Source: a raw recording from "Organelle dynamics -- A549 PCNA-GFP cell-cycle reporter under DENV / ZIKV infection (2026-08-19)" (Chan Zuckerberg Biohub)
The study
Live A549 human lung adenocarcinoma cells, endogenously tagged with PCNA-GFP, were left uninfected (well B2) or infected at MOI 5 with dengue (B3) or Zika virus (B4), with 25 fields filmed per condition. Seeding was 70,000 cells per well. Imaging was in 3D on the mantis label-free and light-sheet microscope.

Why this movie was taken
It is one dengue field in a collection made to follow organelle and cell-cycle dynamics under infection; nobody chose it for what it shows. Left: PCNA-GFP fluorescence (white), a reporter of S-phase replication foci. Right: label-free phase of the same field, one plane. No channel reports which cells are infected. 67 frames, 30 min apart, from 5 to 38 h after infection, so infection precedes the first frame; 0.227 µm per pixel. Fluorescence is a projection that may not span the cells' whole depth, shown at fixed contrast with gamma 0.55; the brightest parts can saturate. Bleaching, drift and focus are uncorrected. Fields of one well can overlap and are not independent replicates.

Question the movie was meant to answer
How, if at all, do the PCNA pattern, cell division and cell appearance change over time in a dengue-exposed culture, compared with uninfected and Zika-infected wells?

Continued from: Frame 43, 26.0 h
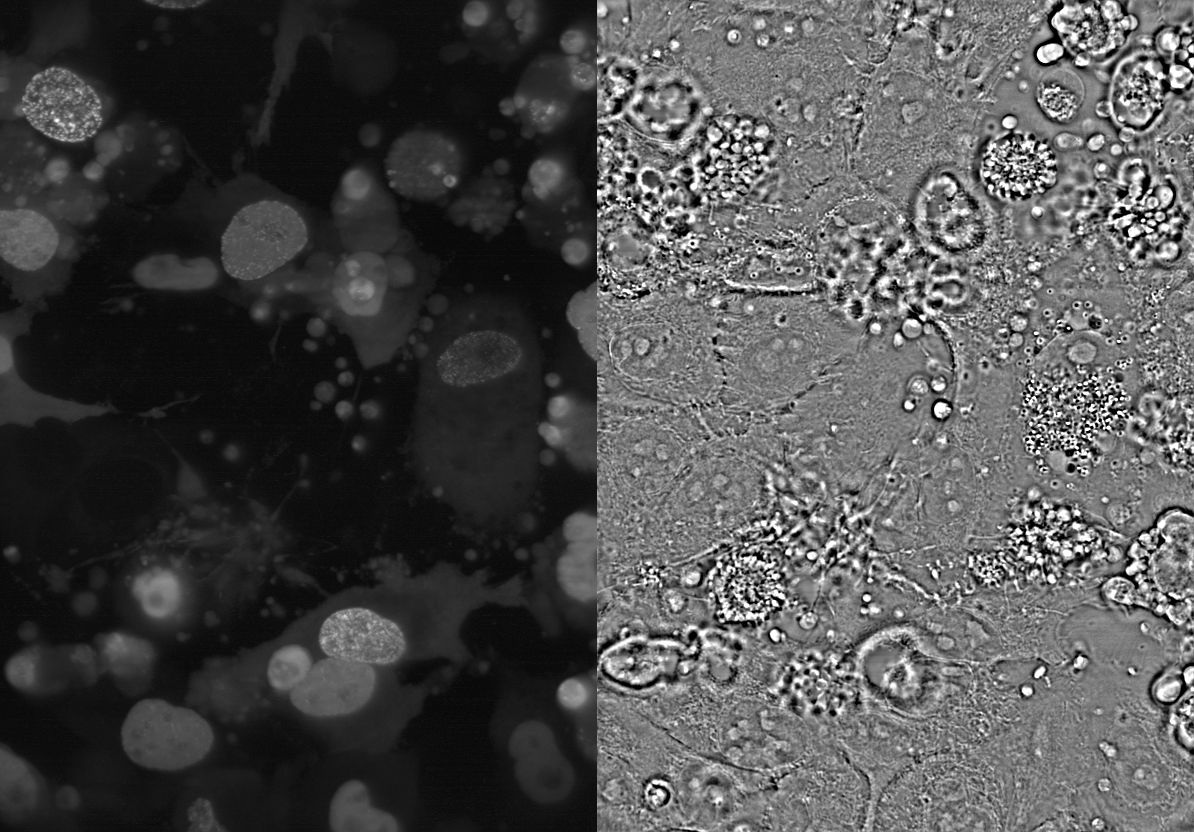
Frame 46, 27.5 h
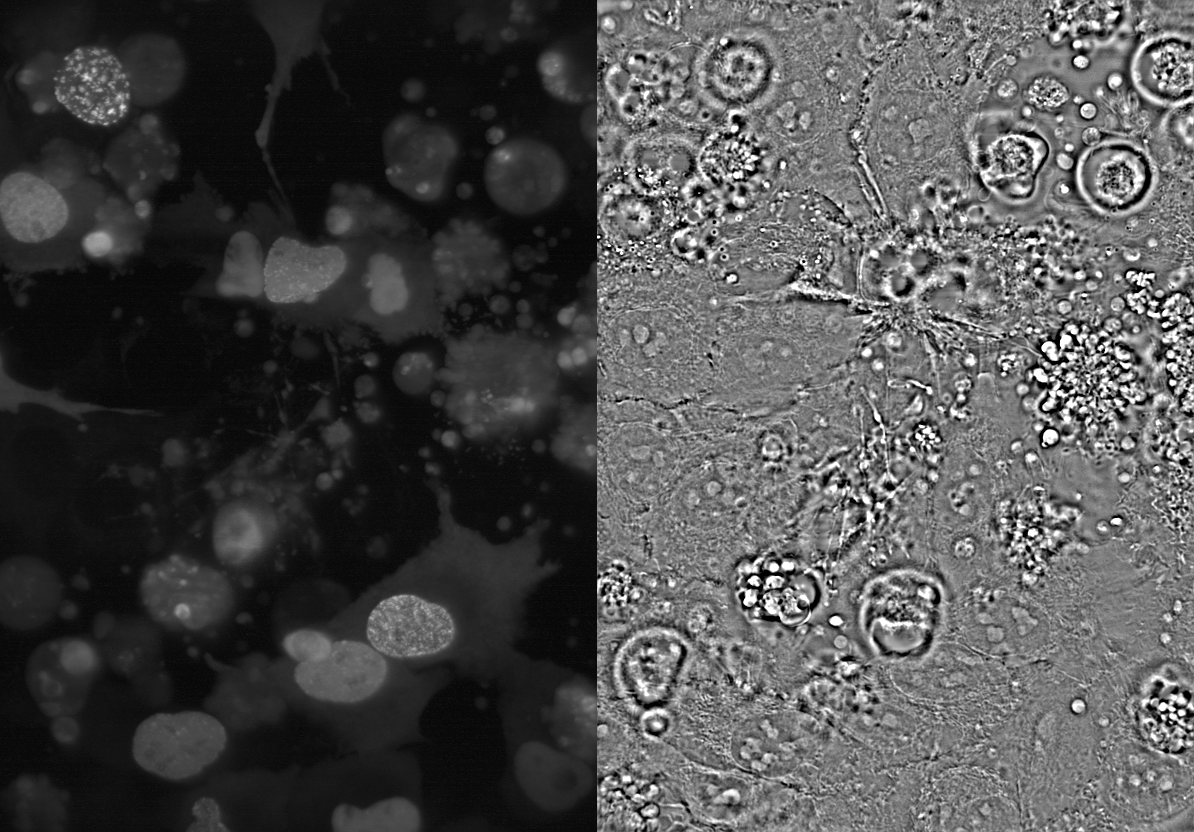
The vacuolated cell finally dies in this dengue-exposed culture. Its nucleus, still carrying weak PCNA foci at 26.0 h, wrinkles and dims as the cell margin pulls in over retraction fibres at 26.5 h. By 27.0 h the cell is violently blebbing, and by 27.5 h it is a granular mass with only scattered bright PCNA. Vacuolation thus lasted many hours, but collapse took about one, as if a late trigger such as caspase activation were responsible. A bright, smooth nucleus touching it at 26.5 h is lost in the same mass, so some fragments may be that neighbour's.

The central cells may be next: their cytoplasm retracts and three nuclei crowd together, the speckled one indenting. Several earlier granular cells at upper right become smooth spheres, fitting secondary necrosis.

Survivors still replicate. The upper-left nucleus gathers PCNA into larger, discrete clusters, suggesting late S, while the replicating paired nucleus keeps coarse foci and its partner stays largely smooth. No mitosis is clear.

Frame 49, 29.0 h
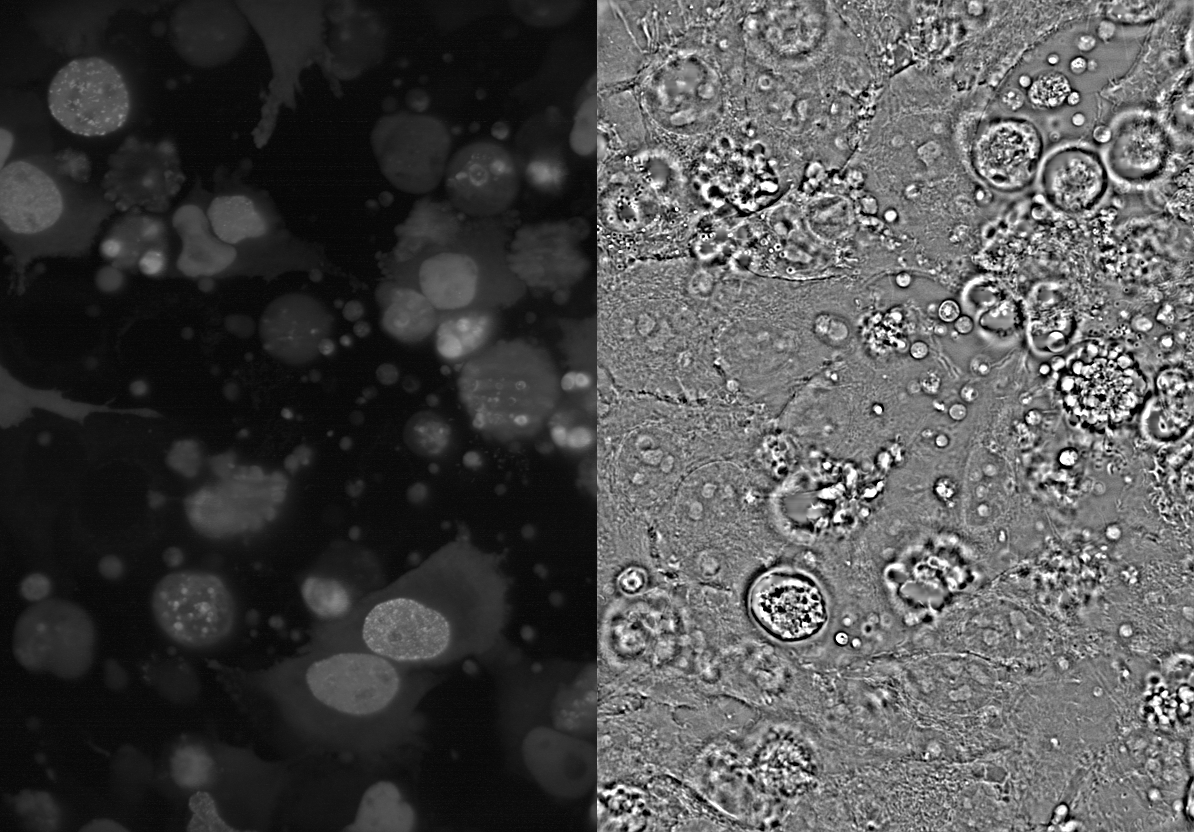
The central cells have pulled apart instead of dying, so the crowding I took as a warning of collapse was at least partly reversible. By 28.0 h one nucleus has separated to the right with its cytoplasm, while the other two withdraw left together, squeezed and bent but intact. The speckled nucleus in that pair is almost smooth by 28.5 h; replication ending, stress or focus could explain it.

Death continues nearby. The large smooth nucleus at lower left bends into a crescent at 28.0 h, loses its outline in a blebbing cell by 28.5 h, and is a granular ball at 29.0 h. An earlier granular corpse balloons on one side at 28.0 h and becomes a smooth sphere by 28.5 h, as expected when the membrane fails and water enters (secondary necrosis).

The upper-left nucleus's late-S clusters thin to scattered spots over a smooth pool, so replication still nears completion. The replicating paired nucleus has finer foci. Many flat, PCNA-low cells remain attached, so death is not uniform. No mitosis is clear.

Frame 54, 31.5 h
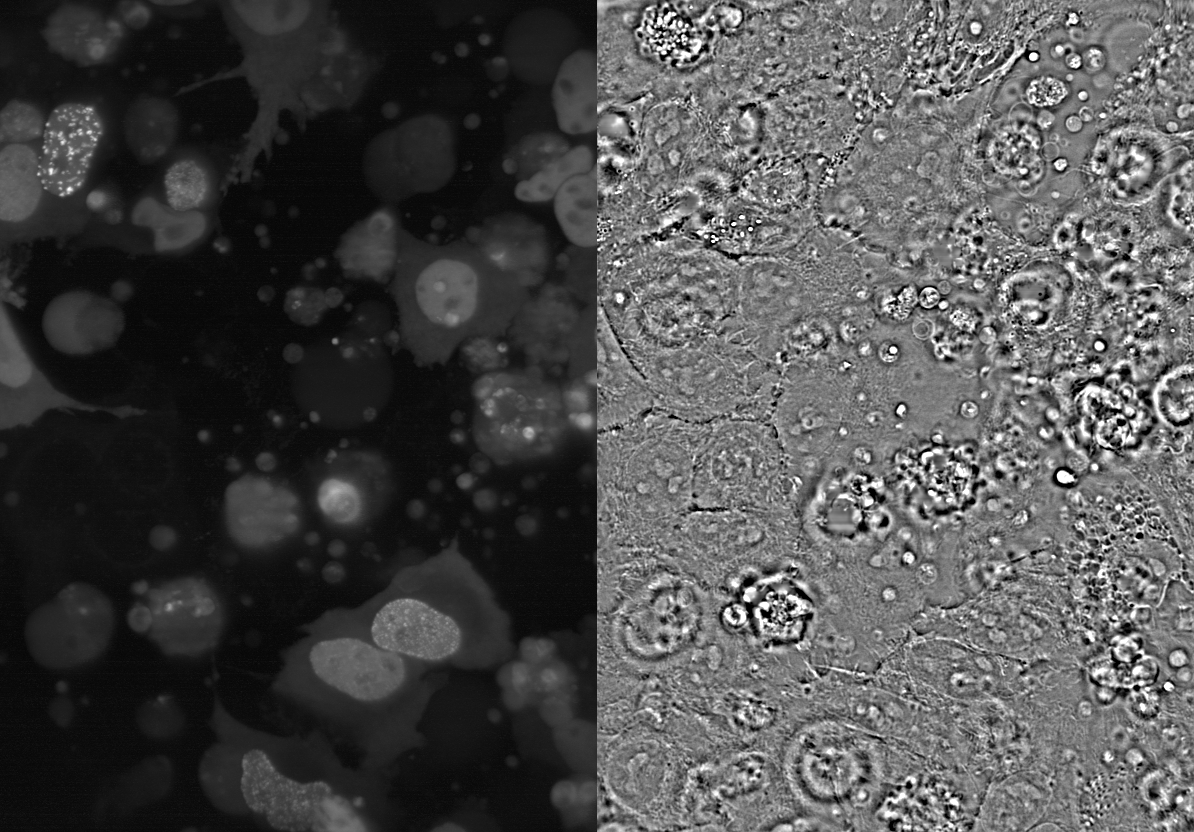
Division resumes briefly, in PCNA-low cells, while death continues in this dengue-exposed culture. Phase shows one at the left retracting over long fibres with condensed chromosomes at 29.5 h, and two small daughters at 30.0 h that respread by 30.5 h. Just below it, a second cell draws in at 30.0 h around a clear metaphase plate, and by 30.5 h two smaller cells lie on either side of a new cleft. Some surviving cells can therefore still pass G2/M and complete anaphase.

Replication persists too. The upper-left nucleus keeps scattered spots through 30.5 h, then PCNA gathers into brighter, larger foci at 31.0-31.5 h while the diffuse pool dims. Clamps are probably being reloaded onto DNA. A last late-S wave, stalled forks or DNA repair are all possible, and PCNA alone cannot separate them. The speckled central nucleus also regains foci by 31.5 h as it rounds up, so its smoothing did not end S phase; squeezing or focus may have hidden them. The lower paired nuclei barely change.

Corpses keep failing: one balloons into a dim disc as PCNA dilutes or leaks out, and a smooth sphere crumples by 31.5 h. A PCNA-low cell at lower right is now packed with vacuoles.

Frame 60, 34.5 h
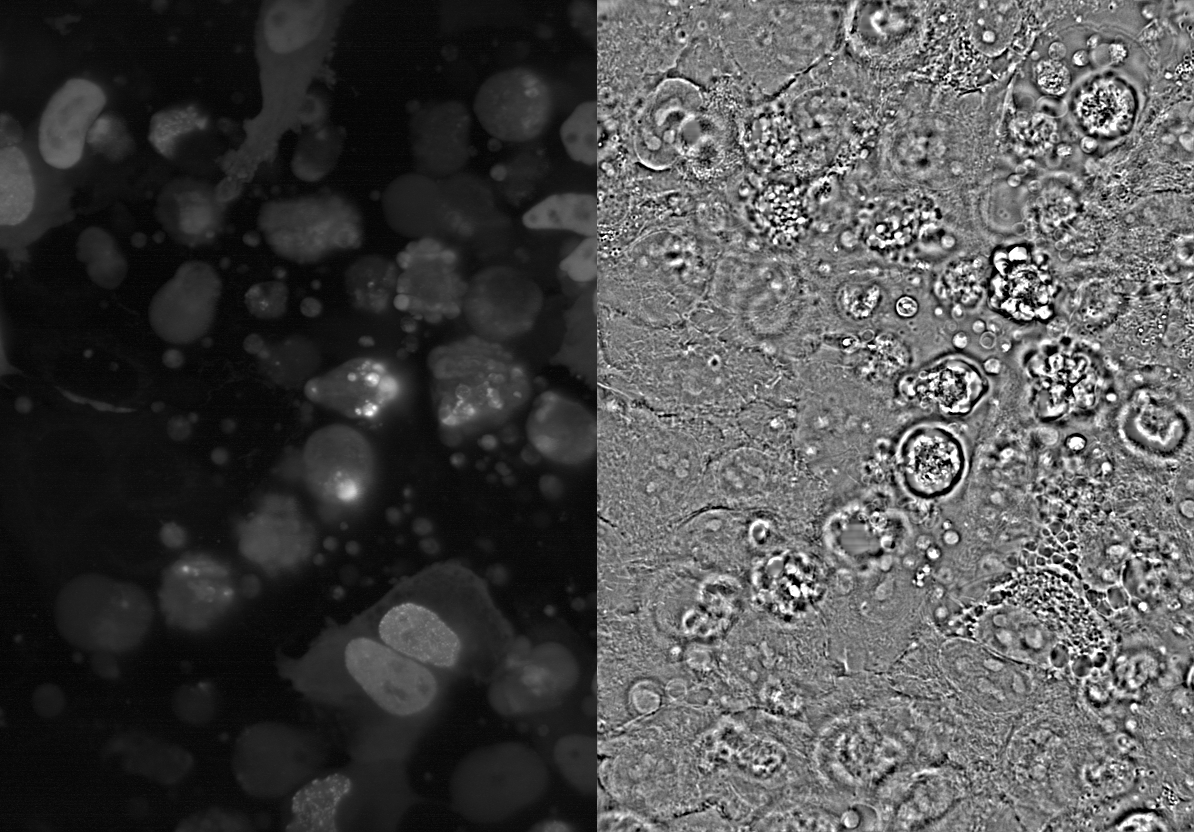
The upper-left nucleus finishes replicating: its bright foci thin at 32.0 h and are gone by 32.5 h, leaving a smooth pool with nucleolar gaps. The 31.0-31.5 h brightening was therefore probably a last late-S wave, and the nucleus now looks G2.

The central cells that had pulled apart now die, so their recovery only delayed death by several hours. The paired cells go first: the speckled nucleus shrinks and its PCNA collapses to one side by 33.0 h while its smooth partner condenses, and both become granular bodies. The right-hand cell, probably the one that separated, is spread at 32.5 h, retracted with a shrunken nucleus at 33.0 h, and blebbed by 34.5 h.

Near the lower edge, the upper of the two paired nuclei remains finely mottled about 17.5 h after its foci appeared at 17.0 h, though the contrast is now weak, so either a long S phase or persistent residual foci are possible. Vacuolation spreads to its cell: small vacuoles arc around this nucleus by 33.0 h and form a honeycomb by 34.5 h, displacing PCNA from that cytoplasm, while those in the adjoining PCNA-low cell enlarge. No mitosis is clear.

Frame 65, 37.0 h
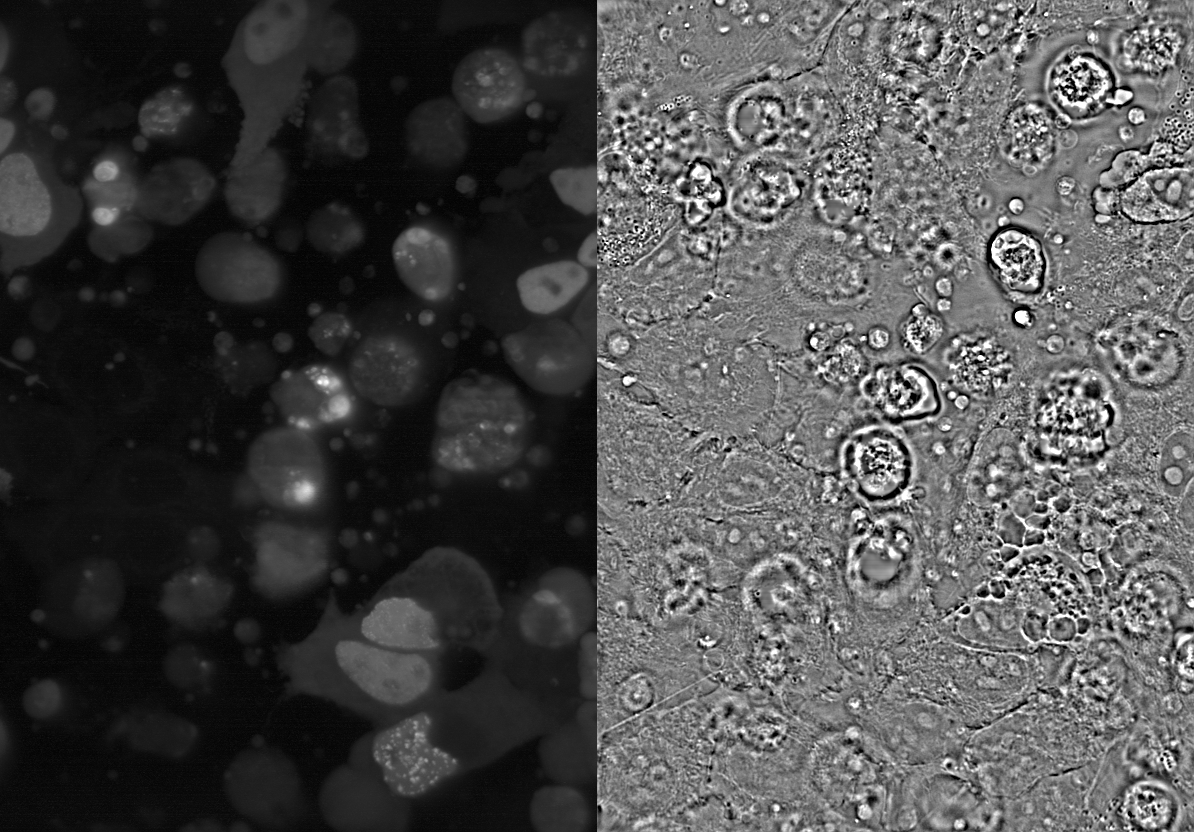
A PCNA-low cell divides even this late in the dengue-exposed culture. At the left it draws in over long retraction fibres at 36.0 h, with a well-formed metaphase plate between two clear spindle regions, and by 36.5 h a cleft crosses the cell, as expected after anaphase and cytokinesis. Spindle assembly is therefore still possible in some survivors.

Death also reaches another apparently post-replicative cell. The smooth bean-shaped nucleus at upper left, probably the G2-like one, is intact at 36.0 h and shrinks inside a granular, blebbing cell at 36.5 h. A compact body with two bright PCNA lobes lies there at 37.0 h, but a similar two-lobed corpse already touched the nucleus at 35.5-36.0 h, so which cell it came from is unclear. The long survival and sudden collapse fit apoptosis, with the trigger still unknown. The blebbed right-hand central cell condenses by 35.5 h into a small body with PCNA-rich lobes.

Replication persists in survivors: a nucleus near the lower edge, in a cell moving toward the pair, resolves its fine foci into discrete bright ones, suggesting later S phase. The paired nuclei deform and stay only faintly mottled as vacuoles enlarge around the upper one, in both its own cell and the PCNA-low neighbour.

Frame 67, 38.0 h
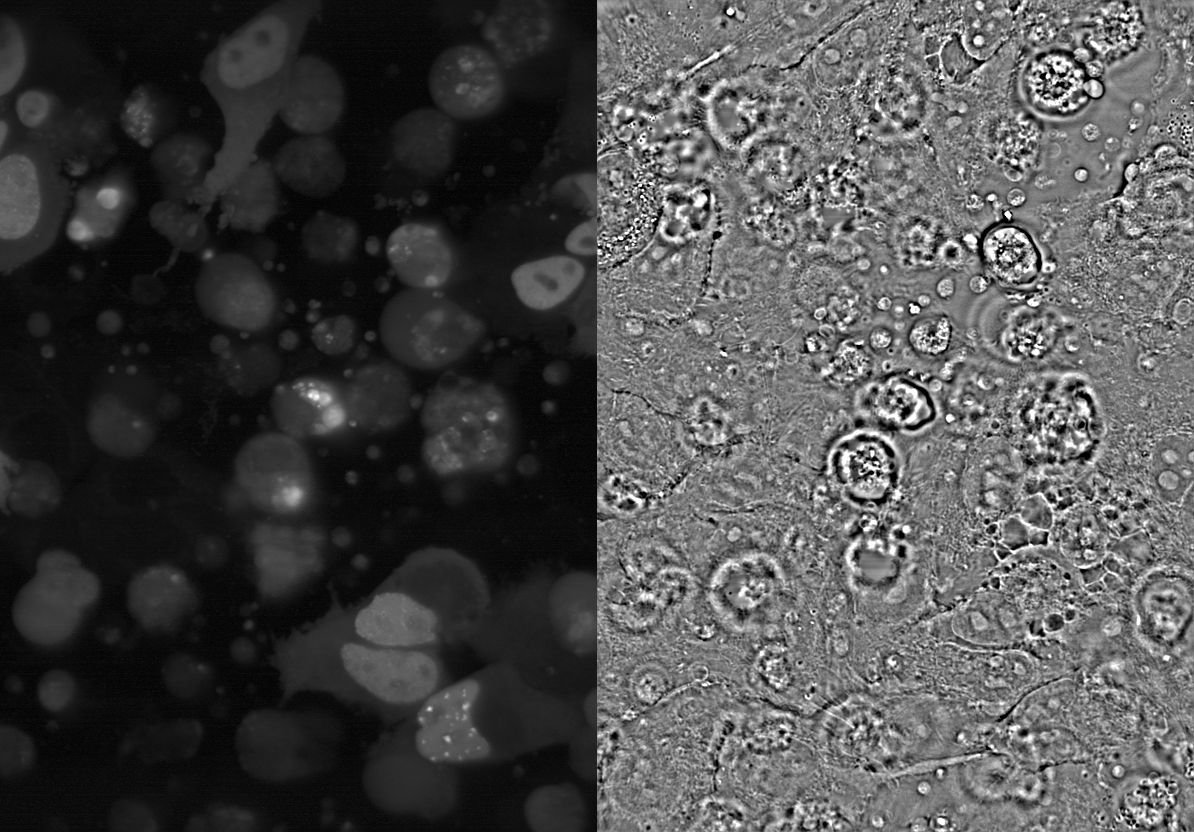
Late S phase is advancing in a survivor as this dengue-exposed culture ends. The replicating nucleus near the lower edge consolidates its many PCNA foci into fewer, brighter ones over a smoother pool by 38.0 h. Most forks have probably terminated while the last late-replicating domains finish, but the movie stops before it clears. The paired nuclei beside it stay intact and only faintly mottled, so their S-phase status is uncertain.

No further collapse or mitosis is clear. One granular central corpse loses its speckled PCNA by 37.5 h, fitting protein leakage, though floating out of focus could also dim it. Another drifts inward, as a detached body would. Vacuoles persist beside the paired nuclei.

Overall, the culture shifts from frequent division early to widespread death that began at about 17.5-18 h, while some cells keep replicating and a few PCNA-low cells still divide at 30 and 36 h. PCNA shows no uniform S-phase block. Attributing the deaths to dengue requires the uninfected and Zika wells, and an infection marker for individual cells.

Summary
PCNA clamps encircle DNA at replication forks, so foci mark S phase and their dispersal marks its end; at mitosis, nuclear breakdown spreads PCNA through the cell. From 5 to about 15.5 h, this dengue-exposed culture cycles asynchronously. Nuclei gain foci within 30-60 min, coarsen them in late S and clear them (6.5, 14.0, 16.0 h), and several cells divide (7.5-10.5 h; PCNA-low cells near 14 h), about 1.5-2.5 h after their foci clear.

The first cells die at 17.5-18.0 h. They contract, bleb and fragment, usually within an hour or two, and some later swell into smooth spheres. This resembles apoptosis followed by secondary necrosis. Deaths strike both replicating and smooth nuclei, including a cell that had spent about 5.5 h in apparent G2 (20.0 h), dominate by 23.5-27.5 h and continue to about 37 h. Around 20 h several nuclei also lose their foci abruptly, and at least one later regains them. After 20 h the clear divisions are in PCNA-low cells (two at 29.5-30.5 h, one at 36.0-36.5 h). Some survivors still finish S phase (25.5, 32.5 h) or reach its late pattern (38.0 h).

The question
This movie answers partly. PCNA shows no uniform S-phase block: foci appear, mature and clear both early (5.0-6.5 h) and late (32.0-32.5 h). Long S phases are not specific to dengue: the kidney-shaped nucleus took about 16 h (9.5-25.5 h), but one uninfected nucleus held foci from about 8 to 37 h, against about 7 h in HeLa cells [PMC3447815]. Division is frequent until about 15.5 h and rare after 20 h, partly because fewer live cells remain. Appearance changes most. Granular, high-contrast material covers about 14% of this field at 5 h and 48% at 38 h. Another dengue field rises from about 6% to 40%; one Zika field rises later, mainly after 24 h, from about 5% to 30%; two uninfected fields stay at or below about 12%, remain confluent and still contain rounded, probably mitotic cells after 27 h. With imaging on the same schedule, light or ageing medium alone is therefore an unlikely cause, and the deaths go with virus exposure. Dengue can kill A549 cells in other work [PMC3817122]. Still, infection is unmarked, each condition is one well, and few fields were compared, so individual deaths cannot be assigned to infection.

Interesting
1. Around 19.5-21.5 h, as deaths mount, four S-phase nuclei lose most of their foci contrast without first forming the usual large late clusters. The kidney-shaped one stays smooth until 22.5 h, then resumes and passes through late S. Replicating nuclei in two uninfected fields did not do this over the same hours. A replication pause from interferon or stress signalling is possible; local focus is a weaker explanation because other nuclei stay sharp. Confidence is moderate for the fading and low for cause. Test with EdU pulses, γH2AX and RPA staining, plus dengue NS3 staining.

2. Many flat PCNA-low cells remain attached at 27.5 and 38.0 h while many PCNA-bright cells have died, and they supply the late divisions, so they are not simply quiescent. They may be less permissive or less light-sensitive, though some also died. Confidence is low without counts. Test by tracking fate against initial PCNA level, staining dengue E protein, and including unlabelled cells and a no-illumination control.

3. Two nuclei bleb strongly around 20 h, one to two hours or more before their cells collapse. Weakened lamina may precede death, but some nuclei already had blebs at 5.0 h. Confidence is moderate for timing and low for mechanism. Test with a lamin reporter, a live caspase-3 sensor and a caspase inhibitor in all three wells.

